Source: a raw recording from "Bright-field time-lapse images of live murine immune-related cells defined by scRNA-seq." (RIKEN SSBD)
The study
Single live mouse cells were filmed in bright field, then isolated by an automated cell picker and profiled by single-cell RNA sequencing, which gave each cell its type. One set covers three cell lines; the other, which includes this movie, covers primary peripheral blood mononuclear cells (CD4+ T, CD8+ T and B cells).

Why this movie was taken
It is one of many single-cell recordings that pair a cell's appearance over time with its sequenced type; it was not chosen for any event and may be uneventful. It shows one primary CD4+ T cell. Greyscale transmitted light, one focal plane, Nikon Ti2-E inverted microscope, 20x objective; there is no fluorescent marker, and brightness is optical contrast that depends on focus. 30 frames, 1 min apart, 0 to 29 min. The field is a 32 x 32 µm crop, enlarged 4x from 100 x 100 pixels (0.08 µm per pixel as shown), with fixed contrast and no frames dropped or averaged. The crop appears to be re-centred on the cell in each frame (inferred), so travel cannot be read. No treatment or control is recorded; medium, temperature and substrate are unknown.

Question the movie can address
How do the cell's outline, size and internal bright-field texture behave over 29 min, if they change at all?

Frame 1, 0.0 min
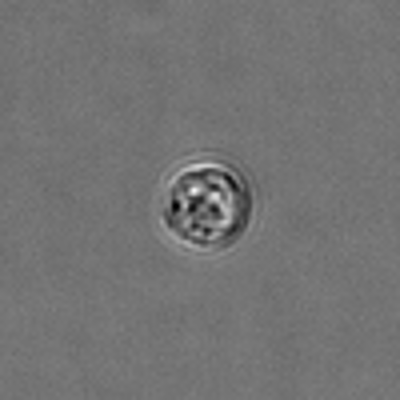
This CD4+ T cell is round and unpolarised, as expected of a circulating lymphocyte with nothing obvious to crawl on or respond to. Its outline is smooth and close to circular, about 7 µm across, with no leading lamellipod, trailing uropod or blebs in this focal plane. Resting T cells elsewhere are known to keep this shape through a tense actin cortex, linked to the membrane by ezrin-family proteins and covered in microvilli too fine to resolve here. Chemokine or antigen-receptor signals loosen that cortex, and the cell then polarises within minutes.

In such cells the nucleus fills most of the volume, leaving a thin shell of cytoplasm with a few mitochondria and lysosomes. The coarse mottling probably combines condensed chromatin with organelles pressed against the nucleus, and the paler, less textured crescent along one side may be cytoplasm beside an off-centre nucleus. Without a marker neither can be assigned, since focus also sets which spots look dark or bright.

The intact, sharp edge gives no sign of swelling or rupture, though one frame cannot prove viability. The recording asks whether the cell holds this shape and internal arrangement over 29 minutes, before its transcriptome was sequenced to identify it.

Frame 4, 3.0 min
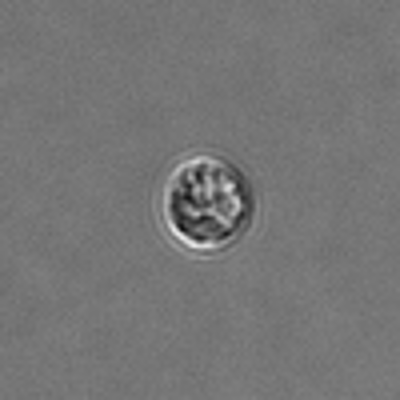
The CD4+ T cell keeps its rounded, unpolarised form while the pattern inside it is replaced from minute to minute. The spots at the start cannot be followed into the branching pattern at 3 min. Motor-driven mitochondria and lysosomes could cross this small cell within a minute, but in other cells chromatin usually shifts much less over that time. If the mottling is partly chromatin, such a complete change more likely means the nucleus or whole cell is turning, as a weakly attached lymphocyte can, bringing new structures into the focal plane. A focus shift may add to it, since the rim contrast also changes.

The outline becomes slightly oval at 2 min and its long axis differs at 3 min. The cortex may be deforming mildly, or a not-quite-spherical cell may be rotating; no lamellipod or uropod forms. The pale or dark crescent stays on the same side despite the interior change, so my earlier reading of it as cytoplasm is weaker, and uneven illumination could explain it.

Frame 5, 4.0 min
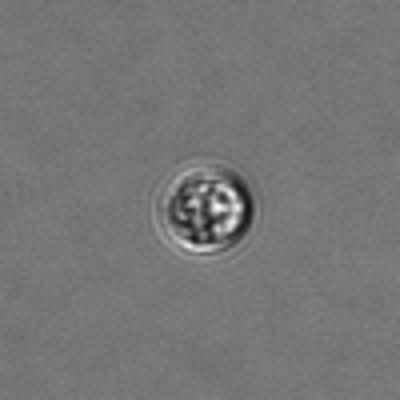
The CD4+ T cell rounds up again and turns over its internal pattern once more, still without polarising. The slight elongation at 3 min is gone by 4 min: the longer axis shortens by roughly half a micrometre while the width barely changes. A tense cortex pulling a mild deformation back toward a sphere would do this, as would a slightly oval cell tipping its long axis out of the focal plane.

The branched pattern gives way to bright lobes arranged in an arc beneath one side of the cell. These may be organelles clustered beside the nucleus, or the nuclear margin refracting light. Because nearly all landmarks are lost within a minute, turning of the cell or nucleus still fits better than chromatin rearranging in place.

The dark crescent beside the arc has deepened sharply, so steady uneven illumination may fix its side but cannot explain its strength; tilt, local thickness or focus must also have changed.

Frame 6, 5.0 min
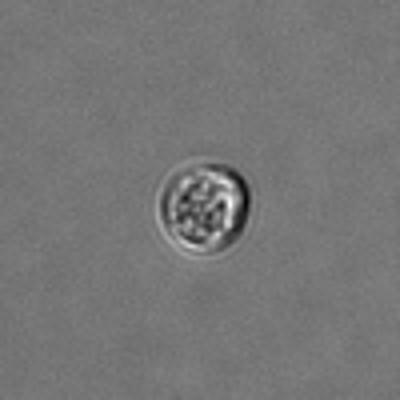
The CD4+ T cell stays unpolarised, and its surface deforms only slightly. One flank beside the dark crescent flattens, giving a faintly angular outline, while overall width remains about 7 µm. Small local changes in cortical tension could do this, as could a slightly irregular cell tilting. No lamellipod, uropod or bleb accompanies it.

Inside, the coarse lobes of 4 min give way to finer, lower-contrast spots, partly enclosed by a bright band. That band lies where the arc of lobes was, beneath the same crescent. It may trace the margin of a large nucleus, with the spots as chromatin or overlying organelles, but a refractive effect of the rounded cell would look similar.

The fringes outside the cell also tighten, so its height relative to focus has probably changed. I leaned too heavily on turning earlier: with the arc and crescent keeping their side, a focal shift could explain much of this interval's new texture, though turning or organelle movement may still contribute.

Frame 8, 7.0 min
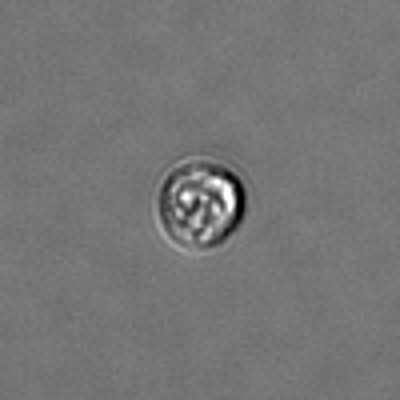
The CD4+ T cell holds its rounded, unpolarised form, and a shift in its height relative to focus probably accounts for much of its new appearance. At 6 min the dark crescent weakens, the opposite rim brightens, and irregular dark patches fill one side of the cell. By 7 min the rim has darkened almost all the way round, most strongly at the crescent, over a thick bright arc with coarse lobes inside. A rim that darkens on all sides together is what a change in focal height gives; rearrangement inside the cell alone would leave it largely unchanged. The arc and crescent recall 4 min, but the lobes do not overlap with those of 4 min, so this is not the same interior coming back into view. Other lymphocytes filmed in this set also keep their rim shading on one side while their outlines change, so that side probably reflects the light path more than cell structure. Turning or organelle movement remains possible.

The flank flattened at 5 min looks rounder at 6 min and faintly angular again at 7 min, so it is not evidence of progressive cortical contraction. Width stays near 7 µm, the small differences being within what focus does to the edge. With no bleb, swelling or lamellipod, the cortex appears to be holding its shape, as expected of a resting lymphocyte.

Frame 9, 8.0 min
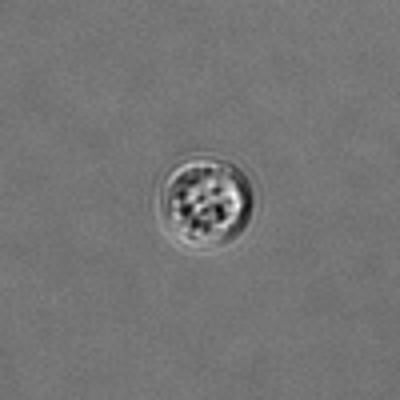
The CD4+ T cell stays round and unpolarised, and its interior now appears as separate dark spots instead of the bright lobes of 7 min. The spots, roughly 0.5–1 µm across, are scattered over most of the cell but absent from the crescent side. Mouse nuclei are known to cluster pericentromeric heterochromatin into compact chromocentres of about this size, so the pattern could be condensed chromatin in a large nucleus. Mitochondria or lysosomes lying over the nucleus could look similar.

The cell probably did not build these spots within a minute: the crescent also softens, the opposite rim brightens and the outer fringes multiply, so its height relative to focus has changed and a different layer may now be sharp. The dark spots do not simply sit where the bright lobes were, as a plain reversal of contrast in place would require, so turning or organelle movement may contribute too.

The angular flank is round again and width remains about 7 µm, giving no sign of lasting contraction, swelling or protrusion.

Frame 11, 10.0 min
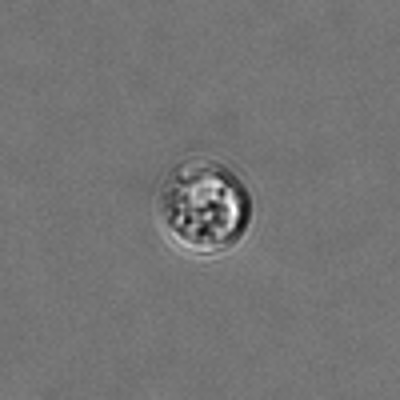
The CD4+ T cell remains unpolarised, but its margin becomes less uniform, which suggests a small tilt or local surface deformation. At 9 min a smooth grey strip about 1 µm wide lies between the mottled interior and the edge, below the crescent. By 10 min it has given way to a bright rim, the flank above the crescent is straight again, and next to that flank a paler pocket about 1–2 µm across lies between interior and edge. Either could be organelle-poor cytoplasm beside an off-centre nucleus; the pocket could also be an early shallow bulge where the cortex has loosened. Each appears clearly in only one frame and overall width is still about 7 µm, so I would not call either a bleb or lamellipod.

The scattered dark spots of 8 min give way to a mixed pattern at 9 min, then gather mostly in the half of the cell away from the pocket. The rim shading shifts as well: the crescent's centre swings about 30° toward the straightened flank by 10 min, and the bright arc strengthens along the opposite lower edge. Focus alone should leave those sides in place, so tilt, turning or a shape change probably contributes, although a change in the cell's position under the light would also do this.

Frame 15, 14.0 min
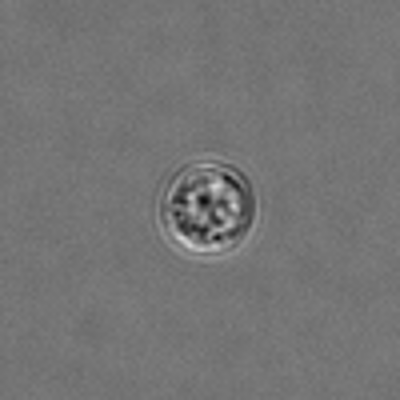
The CD4+ T cell returns to a nearly circular, unpolarised outline, so its slight irregularities are reversible and not the start of crawling. The pale pocket and straight flank of 10 min are largely gone a minute later. The cell then looks slightly oval at 12 min and faintly angular beside the crescent at 13 min, before evening out by 14 min at about 7 µm across. This weakens my suggestion that the pocket was an early bulge; an off-centre nucleus briefly tilted into view, or a small dent that cortical tension smoothed out, fits better.

The interior still turns over every minute, from curved bands to coarse lobes, then streaks and scattered dark spots, with no landmark I can follow securely. By 14 min the mottled region is ringed by a thin, smoother shell, as expected of scant cytoplasm around a large nucleus, though fringes at a rounded edge could mimic it. The crescent has shrunk to a short arc while the rim looks more even around the cell, which would suit a more level position. Tilt or turning plus focus drift remains likelier than repeated nuclear reorganisation.

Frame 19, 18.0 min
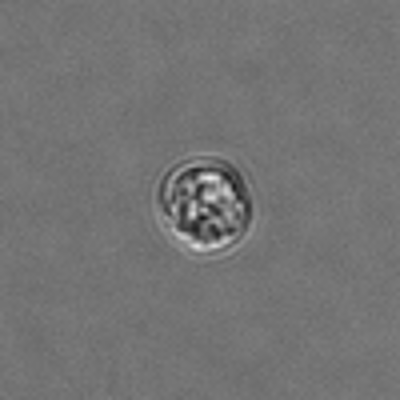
The CD4+ T cell stays unpolarised, but by 18 min its surface and interior are less concentric than at 14 min. A smooth, thin shell, under 1 µm wide, now separates the mottled region from the edge on one side. It ends at a faint shoulder where the neighbouring flank is flattened. A large nucleus sitting off-centre would expose such a strip of organelle-poor cytoplasm; a shallow local bulge of the cortex is also possible. The shell stands out in this one frame only, and the cell is still roughly 7 µm across, so I see no established protrusion.

The dark crescent broadens, sits slightly further round the rim at 16–17 min, then returns and thins. These swings are only about 15°, no larger than the scatter seen in other round lymphocytes of this set, so they are weak evidence for tilt or turning and small focus changes could produce them. A dark hook near the margin at 15 min is gone a minute later, and the interior spots again cannot be followed. They give no evidence that chromatin itself is rearranging.

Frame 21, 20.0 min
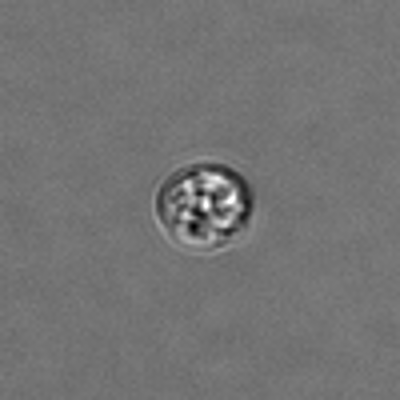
The CD4+ T cell stays rounded and unpolarised, and the shell and shoulder of 18 min prove temporary. Both are gone by 19 min, when a small, paler patch lies at the margin near the shell's former place and a different flank looks straight. By 20 min that flank has rounded out and the cell is slightly broader than tall, still about 7 µm across. A cortical bulge could retract within a minute, but the lack of any persistent or growing protrusion favours small tilts or brief dents over the start of crawling.

The interior changes again, to coarse bright lobes and one compact dark spot with a smooth pale border near the edge opposite the crescent. The spot could be a chromocentre or an organelle cluster, but I cannot trace it securely from 19 min. The strong bright rim at that edge also fades and the crescent spreads around more of the margin, so focus and tilt probably changed together.

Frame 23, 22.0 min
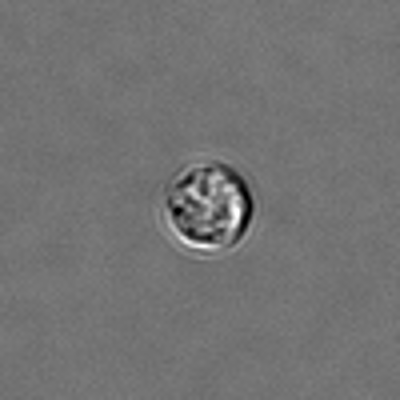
The CD4+ T cell shifts from slightly oval to briefly domed and back to nearly round, still without polarising. At 21 min it narrows toward one side, where a smooth grey margin up to about 1 µm wide separates the mottled interior from the edge. This is probably organelle-poor cytoplasm exposed beside an off-centre nucleus as the cell tilts, though a shallow cortical bulge would look similar. By 22 min the margin is gone and the flank under the crescent is faintly angular, so no protrusion has become established.

The cell also looks half to one micrometre narrower at 22 min than at 20 min, but its height is little changed and the rim has switched to strong dark and bright arcs. Tilt and focus explain that better than volume loss.

The compact dark spot of 20 min has a dark patch within about 0.3 µm of its place at 21 min, so it may simply have stayed there while its contrast weakened. The darkest spot at 22 min lies at a different part of the margin, and is more likely another organelle or chromatin cluster than the first one carried round by turning.

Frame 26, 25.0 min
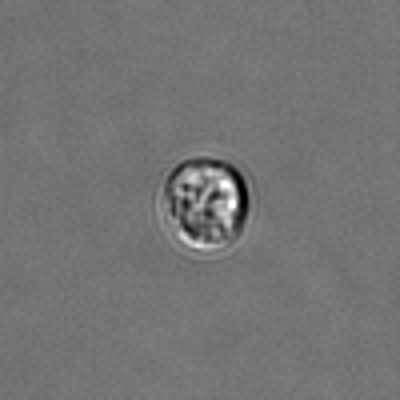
The CD4+ T cell stays unpolarised, and its interior offers no secure sign that the cell turns. A compact dark spot at the margin opposite the crescent at 22 min could be matched at 23 min to a similar spot about 2 µm further round the edge, as turning or transport of an organelle cluster would produce. However, a second, fainter dark patch at 22 min already lies within about half a micrometre of the 23 min position, and the rest of the interior does not rotate along with the spot. One patch fading while its neighbour darkens, through focus or local movement, explains the pair at least as well. Neither spot has a secure match at 24 or 25 min.

The crescent and the bright lobes beneath it keep their side meanwhile, so I would treat them as mainly refraction at the rounded edge, not as landmarks.

The outline passes from nearly round to a slanted oval with one straight flank at 24 min, then at 25 min is taller than wide by somewhat under 1 µm, with a small step opposite the crescent. Tilt of an irregular cell or brief cortical deformation would explain this; the changing long axis argues against sustained polarisation.

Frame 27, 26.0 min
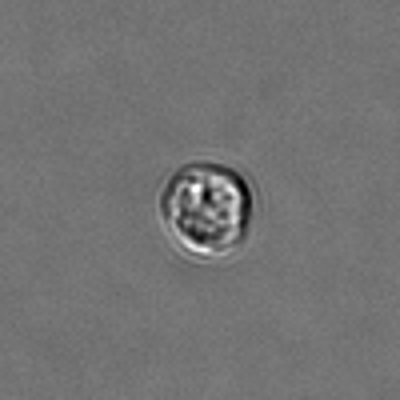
The CD4+ T cell returns to a nearly round, unpolarised outline, probably by tilting or by a dent relaxing. It widens by roughly half a micrometre while its height barely changes, so this is not simply an oval drawn back toward a circle. Most of the gain lies opposite the crescent, where the small step of 25 min gives way to a smooth grey margin just under 1 µm wide. That margin is probably organelle-poor cytoplasm beside the nucleus coming into view, though a focus shift that darkens a previously faint edge would also look like widening. Swelling is not needed to explain it.

A bright band now encloses much of the mottled interior, consistent with the margin of a large nucleus or with refraction. A compact dark spot sits beside a bright one, but neither has a secure match at 25 min, so the possible turn at 22–23 min gains no support. The flank below the crescent has straightened slightly, without a growing protrusion.

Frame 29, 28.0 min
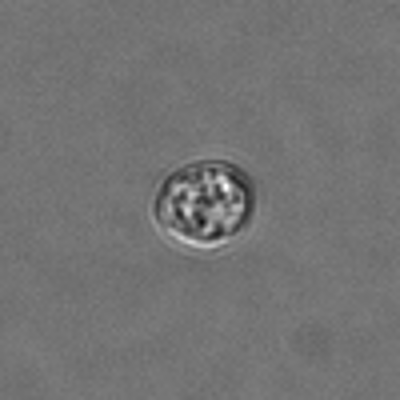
The CD4+ T cell goes from round to distinctly oval, but it forms no leading lamellipod or uropod. At 27 min it is nearly circular, with a smooth grey margin up to about 1 µm wide along one side and the mottled interior pushed toward the other. This fits organelle-poor cytoplasm exposed beside an off-centre nucleus. A bright spot lying near that margin at 26 min has a plausible match somewhat under 1 µm further inward at 27 min, as tilting or turning would produce, though organelle transport could do the same. A dark spot beside it stays within about 0.2 µm of its place, which favours a local movement or focus effect over the whole cell turning.

By 28 min the margin is gone and dark spots fill most of the cell. One axis has lengthened by about half a micrometre while the other has shortened similarly, which argues against simple swelling. An irregular cell tipping its long axis into view, or brief cortical deformation, is likelier. Early polarisation cannot be excluded from one frame, but earlier ovals reversed within minutes. The crescent also weakens, so focus or tilt has changed and the spots need not be rearranged chromatin.

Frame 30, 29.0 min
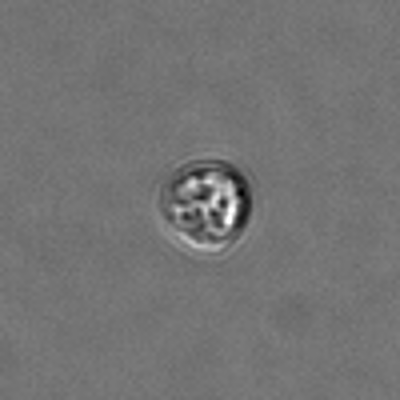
The CD4+ T cell loses the oval shape of 28 min within a minute, so that elongation was not the start of sustained polarisation. Its long axis shortens by roughly half a micrometre while the other changes little, as expected if an irregular cell tips or a brief deformation relaxes. A faint grey margin returns opposite the crescent, probably organelle-poor cytoplasm beside an off-centre nucleus, and the flank below the crescent straightens again.

The scattered dark spots give way to thick, bright, branching bands around a few dark centres, while the crescent deepens beside a bright arc. This arrangement is closest to that at 24–26 min, and the likeness owes much to the crescent and arc, which are mainly refraction at the rounded edge. A change of tilt or focus is therefore a likelier cause than chromatin reorganisation, although the movie does not show which structures have moved.

Over 29 minutes the cell stays about 7 µm across, with no lasting lamellipod, uropod, bleb or swelling. That fits a quiescent lymphocyte with an intact cortex, but neither viability nor activation state can be established from these frames. Turning remains plausible but unproven, because few structures could be followed at one-minute intervals.

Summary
A resting T cell is thought to stay round because a tense actin cortex, held to the membrane by active ezrin-family proteins (PMC7073024), encloses a large nucleus and a thin layer of cytoplasm. This CD4+ T cell stays unpolarised and about 7 µm across from 0 to 29 min, with no lasting lamellipod, uropod, bleb or swelling. Its outline changes only slightly: it is nearly circular at 14 min, taller than wide at 25 min, rounder at 26 min, oval at 28 min and round again at 29 min. Brief cortical deformation or tilting of a slightly irregular cell would explain this.

The interior pattern changes almost every minute, from dark spots at 0 min to bright lobes at 7 min, scattered spots at 14 min and branching bands at 29 min. Frames one minute apart are scarcely more alike inside than frames ten or more minutes apart, and no earlier interior clearly returns. The rim darkens almost all round at 7 min and recovers by 8 min, so focus contributes, but it has not been shown to explain everything. No secure sign of turning was found: the dark spots at 22 and 23 min could be two neighbouring patches.

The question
The movie answers partly. Outline and size are clear at this resolution: the cell stays rounded, averages 7.1 µm across, varies by roughly half to about one micrometre along an axis, and shows no sustained trend (compare 0, 14, 25 and 29 min). Projected width cannot exclude a modest volume change, because focus moves the apparent edge. Texture clearly changes (0, 7, 14 and 29 min), but its cause is unresolved. One focal plane, one-minute intervals and no marker leave turning, organelle movement, chromatin movement and focus drift mixed together.

Four other recordings of the set give some context. A second CD4+ cell also stays round, a third is mostly round but briefly stretches and protrudes, and a CD8+ cell from a plate with the same number stays elongated, with protrusions, for most of its recording. If that cell shared this one's conditions, they did not forbid polarisation. These few cells cannot show what is typical of CD4+ T cells, or establish viability or activation state.

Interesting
First, the interior loses nearly all its landmarks within a minute. The whole cell or nucleus could be turning, or organelles moving, as it shifts through focus. I am confident of the change but not its cause. Two other CD4+ cells and a B cell lose their pattern about as fast, so this is not peculiar to this cell. Imaging every second in z-stacks with DNA and mitochondrial dyes would separate the causes; fixed cells would show the focus contribution.

Second, a smooth grey margin up to about 1 µm wide comes and goes (9, 18, 21, 26, 27 and 29 min). It is probably cytoplasm beside an off-centre nucleus, though a shallow bulge or defocused edge is possible; my confidence is moderate to low. Membrane and nuclear dyes in three dimensions would decide.

Third, the flank beside or below the crescent repeatedly straightens (7, 10, 26 and 29 min, among others). Recurrence near the crescent would be unexpected if the cell turned freely. The two other CD4+ cells keep their rim shading on one side even while changing shape, which makes an optical bias likely for the crescent and possible for the flank. In this cell the shading swings by about 30° near 10 min and stays there, which could be a small lasting tilt or a new position under the light. Confidence is low. Substrate-contact imaging, actomyosin inhibition and rotating the dish would test this.

